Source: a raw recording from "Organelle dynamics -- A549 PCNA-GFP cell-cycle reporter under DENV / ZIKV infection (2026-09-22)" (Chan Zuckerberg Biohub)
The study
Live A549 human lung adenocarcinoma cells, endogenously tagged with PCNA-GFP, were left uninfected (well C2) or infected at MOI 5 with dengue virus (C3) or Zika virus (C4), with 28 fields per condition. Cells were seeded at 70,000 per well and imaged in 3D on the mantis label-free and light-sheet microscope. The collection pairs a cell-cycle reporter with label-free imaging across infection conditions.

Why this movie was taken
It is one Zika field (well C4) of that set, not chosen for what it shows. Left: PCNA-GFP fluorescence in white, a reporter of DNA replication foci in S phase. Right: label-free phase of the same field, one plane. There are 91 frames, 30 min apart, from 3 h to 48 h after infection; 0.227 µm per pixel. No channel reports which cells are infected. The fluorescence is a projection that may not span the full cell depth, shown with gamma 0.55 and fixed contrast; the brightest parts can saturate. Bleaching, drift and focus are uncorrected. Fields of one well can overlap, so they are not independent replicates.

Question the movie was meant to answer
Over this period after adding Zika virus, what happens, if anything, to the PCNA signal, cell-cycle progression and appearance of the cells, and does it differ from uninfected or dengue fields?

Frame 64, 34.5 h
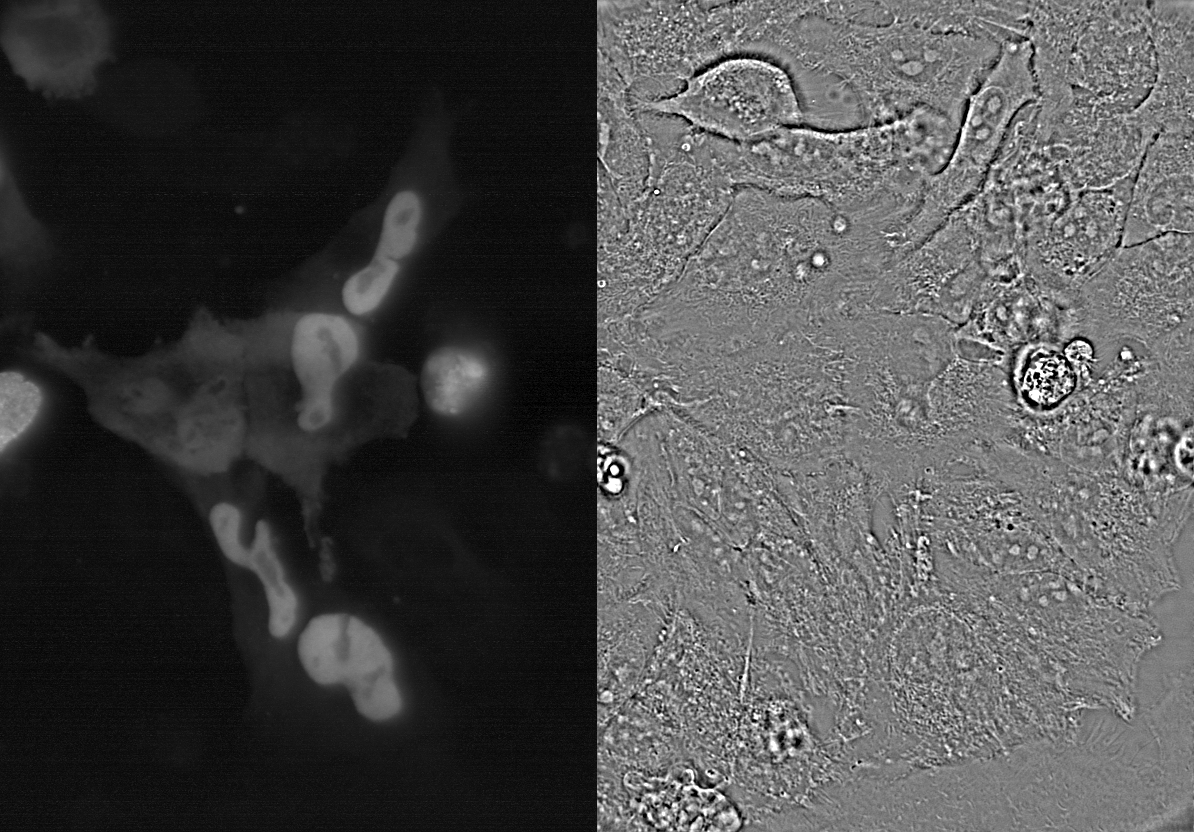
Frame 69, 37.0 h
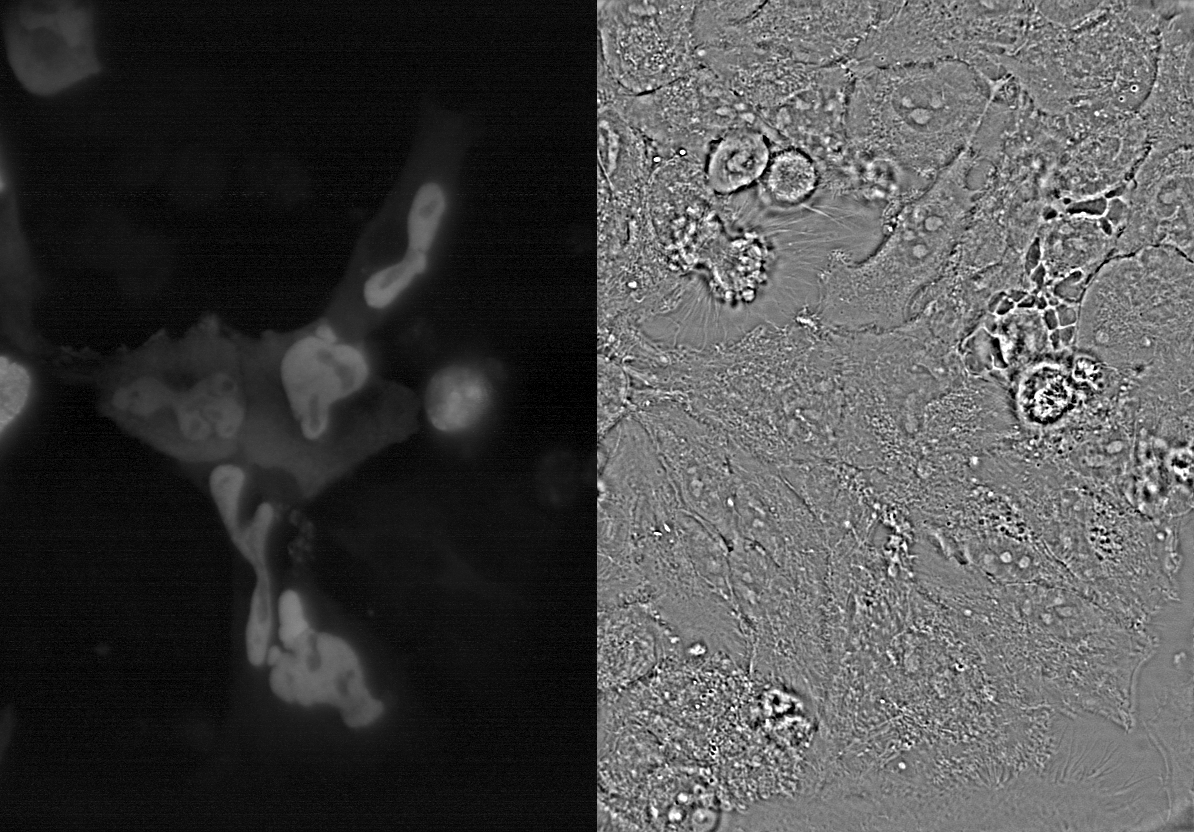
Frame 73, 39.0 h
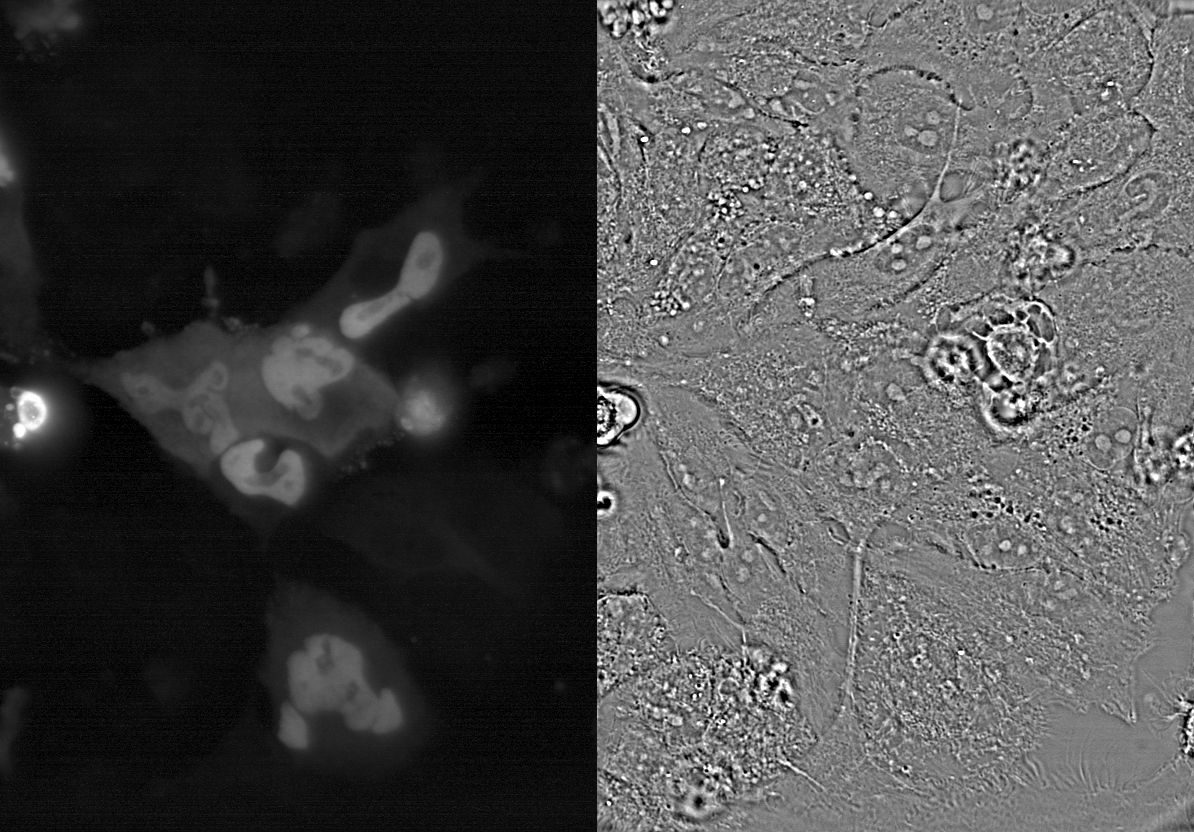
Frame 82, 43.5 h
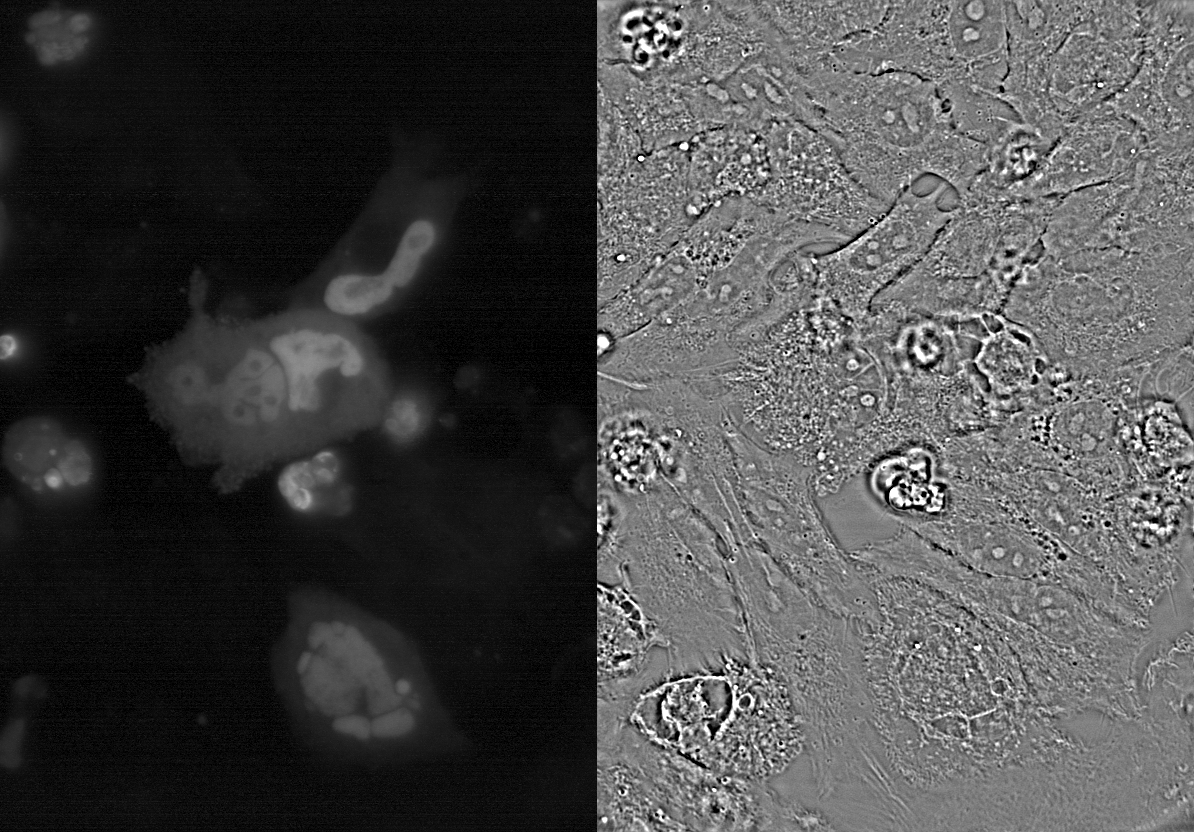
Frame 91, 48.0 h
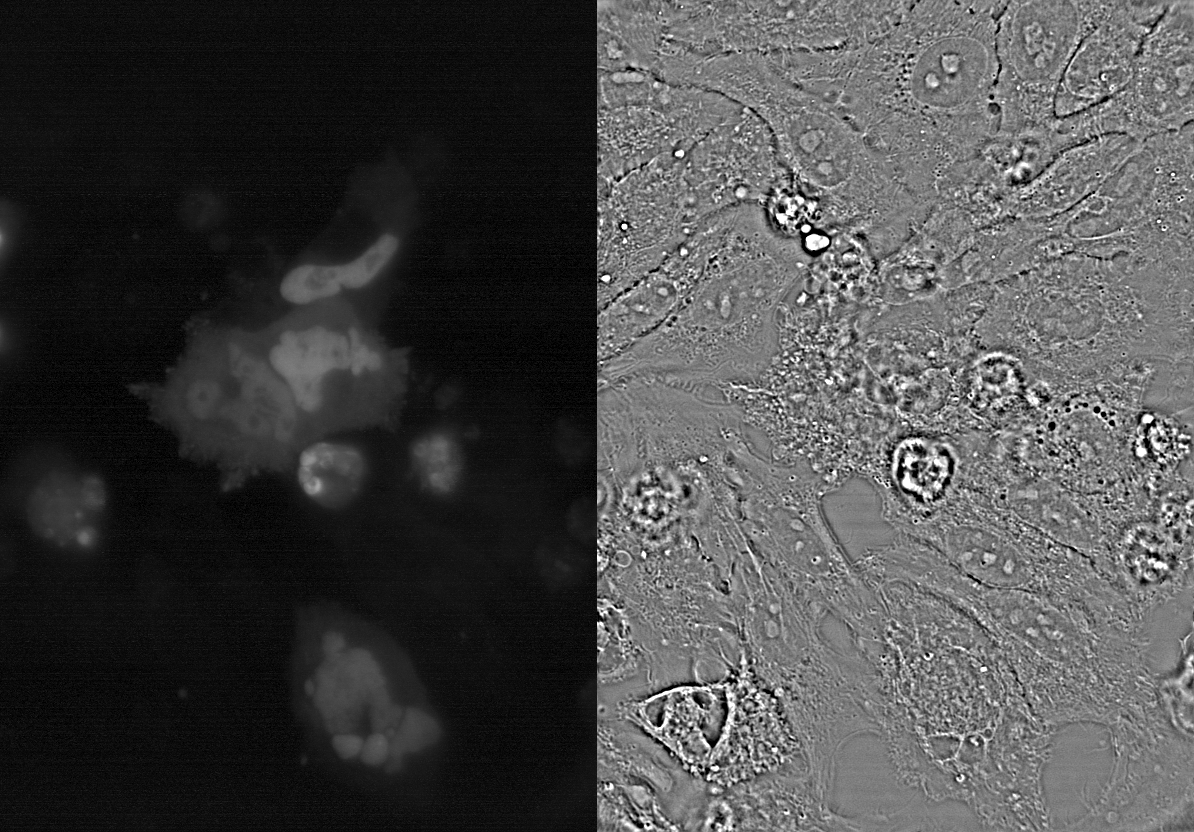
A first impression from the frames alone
A nucleus fragments in interphase beside clear compartments, with no mitosis. This nucleus is a smooth oval to about 31 h, indents by 34.5 h, and by 39 to 43.5 h becomes a main body with several separate-looking pieces that keep PCNA, while the cell stays spread. No rounding or PCNA dispersal is seen, so faulty chromosome segregation does not explain the pieces. Thin-walled clear compartments lie next to them from 42.5 h, but lobing began earlier, so vacuoles may add to rather than start it. It is an unusual interphase route to micronucleus-like bodies that may still be joined by necks.

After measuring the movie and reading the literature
A nucleus blisters without dividing, perhaps leaking
In one cell of a Zika-exposed culture, a nucleus that had finished copying its DNA grew smooth PCNA-filled blisters from its surface without dividing, and when its largest blister vanished at about 38 h the cell body brightened, which may mean the nucleus leaked.

The tests that would settle this cannot be run here: no DNA, lamin or infection marker and only a projection with one phase plane. What follows rests on one nucleus.

That nucleus finishes DNA replication at about 27.5 h and stays a smooth oval until about 31 h. It indents and, at 35.5 h, puts out a bud that swells within two hours. Further lobes arise at several points, enlarge and subdivide, giving about 4-7 pieces by eye from 41.5 h. The cell never rounds and PCNA never disperses as in mitosis, so faulty segregation is excluded.

The reader's "clear compartments" are not beside the pieces. In 4 of 4 overlaid frames the visible ones coincide with PCNA-positive pieces. Vacuoles above or below the phase plane remain possible. A chromatin-poor bleb would look clear and could hold more diffusing PCNA, and published blebs have about half the body's DNA density. The support is mixed: bleb PCNA exceeds the body in 10 of 12 frames, up to 1.6-fold, but is lower in two; phase texture is flatter in only 6 of 12; and thickness or the neighbour's nucleus could brighten a projected bleb.

The reader missed one event. Between 37.5 and 38.0 h the brightest blister vanishes and the same cell's cytoplasm rises 36%, nuclear to cytoplasmic ratio falling from 8.8 to 5.6. Envelope rupture would give this, and bleb first, rupture later is the usual published order. Against it, the nucleus had already dimmed by 31%, no recovery followed, and a neighbour retracted at that moment, so tearing or cell contraction could contribute. A second apparent leak was withdrawn.

Repeats: one dengue field of five other movies has a nucleus with a bright terminal bleb for about six hours before death, and another with a small late bud. Two other Zika and two uninfected fields showed no clear equivalent at 16 frames each, weak evidence since sampling was sparse and my detector failed. Lobed nuclei are common without infection, and the rough shape census shows no consistent infection effect. A Zika cause is therefore untested, and I put it at about 30%.

The nearest paper opened already describes live interphase blebbing followed by rupture. Virus-driven herniation and Zika effects on the nuclear envelope are also reported, and the dataset has no paper. What is left as new is the setting and the many pieces: a new case of a known kind. The existing z-stacks plus DNA, lamin and viral antigen labels would decide it.

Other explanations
1) Micronuclei from a missed mitosis: under 3%; buds grow frame by frame in a spread cell.
2) Vacuoles or swollen ER cutting the nucleus: about 7%. The visible clear compartments coincide with PCNA in 4 of 4 overlays, but one phase plane against a projection could hide vacuoles above or below.
3) Ordinary folded or lobed nucleus: about 7% as the whole account. Uninfected lobed nuclei exist; the zoomed ones keep their lobes, which replicate with the body, and do not swell, subdivide and vanish.
4) Slow dying state: about 10% as the main account, possible contributor. Three dying cells seen shrink within 0.5-1 h; this one stays spread for over 12 h, though its PCNA falls to the end.
5) Overlap with the neighbour's nucleus: accounts for merged contours at 35-37.5 h, may add brightness to the first bleb, and may own the pale remnants; not the pieces at 39-48 h.
Rivals for trigger, not exclusive: pressing or pulling by the neighbour, about 30% (the first bud arises at the contact, later ones elsewhere); phototoxicity or culture stress, not excluded.
Rival for the leak: contraction or thickening of the cell as the neighbour retracts would also brighten cytoplasm, about 25%; tearing of the bleb by the neighbour is also possible.

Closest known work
Nearest: PMC13761373 (opened, passages): NLS-GFP time-lapse of blebs in MEFs and HT1080; blebs form in interphase, usually precede rupture, cause repeated ruptures, and secondary blebs are often short-lived. Same: bud first, possible leak later, several blebs. Differs: no infection, blebs typically within 12 h of mitosis, first to third blebs described rather than many pieces. What is left as new is only the setting (a virus-exposed, post-replication A549 nucleus) and the number of pieces.
PMC11883270 (opened, passages): blebs are interphase herniations distinct from micronuclei, with about half the body's DNA density; no PCNA or virus in the passages read.
PMC3206950 (opened, passages): interphase budding through lamina breaks in COLO 320DM; mentions herniations caused by HIV Vpr and reovirus sigma1s (those papers not opened), so virus-linked herniation is a known kind.
PMC7354628 (opened, passages): Zika and dengue alter nuclear pores and envelope in Huh-7; cites others for NS3-lamin association with nuclear extrusion sites and kidney-shaped nuclei (not opened). Fixed cells, no live budding in the passages read.
PMC7529418 (abstract only): spontaneous rupture in lamin deficiency. PMC3342953 is not in the open collection.

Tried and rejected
Automatic bright-bleb detector and solidity census over six movies: the detector missed the visible blebs in frames 66-70 and in dengue, and inspected hits were lobed or overlapping nuclei or neighbouring cells, so not used as evidence. It did give 3 hits in one uninfected field, and the share of late objects with solidity below 0.9 (0.42, 0.42 other Zika; 0.37 dengue; 0.26, 0.41 uninfected; 0.78 this field) shows no consistent infection effect, which goes against a Zika-specific change.
An apparent second leak at frames 80-81 was not reproduced by a fixed ring: withdrawn.
Frame 80 in a check had a wrong coordinate; its cytoplasm column is unreliable and not used; the frame 90 disk may sit at a bleb edge.
A crown of bright beads in Zika C_4_0024 is debris of a dying cell over or in a neighbour, not blebbing.
Frame differences show no repeated or spliced frames.
Projection check: it could make separate pieces appear joined or joined pieces separate, and could brighten a thick or overlapping bleb; it cannot create the smooth-to-lobed sequence. Bleaching or focus could cause slow dimming but not a local bud.

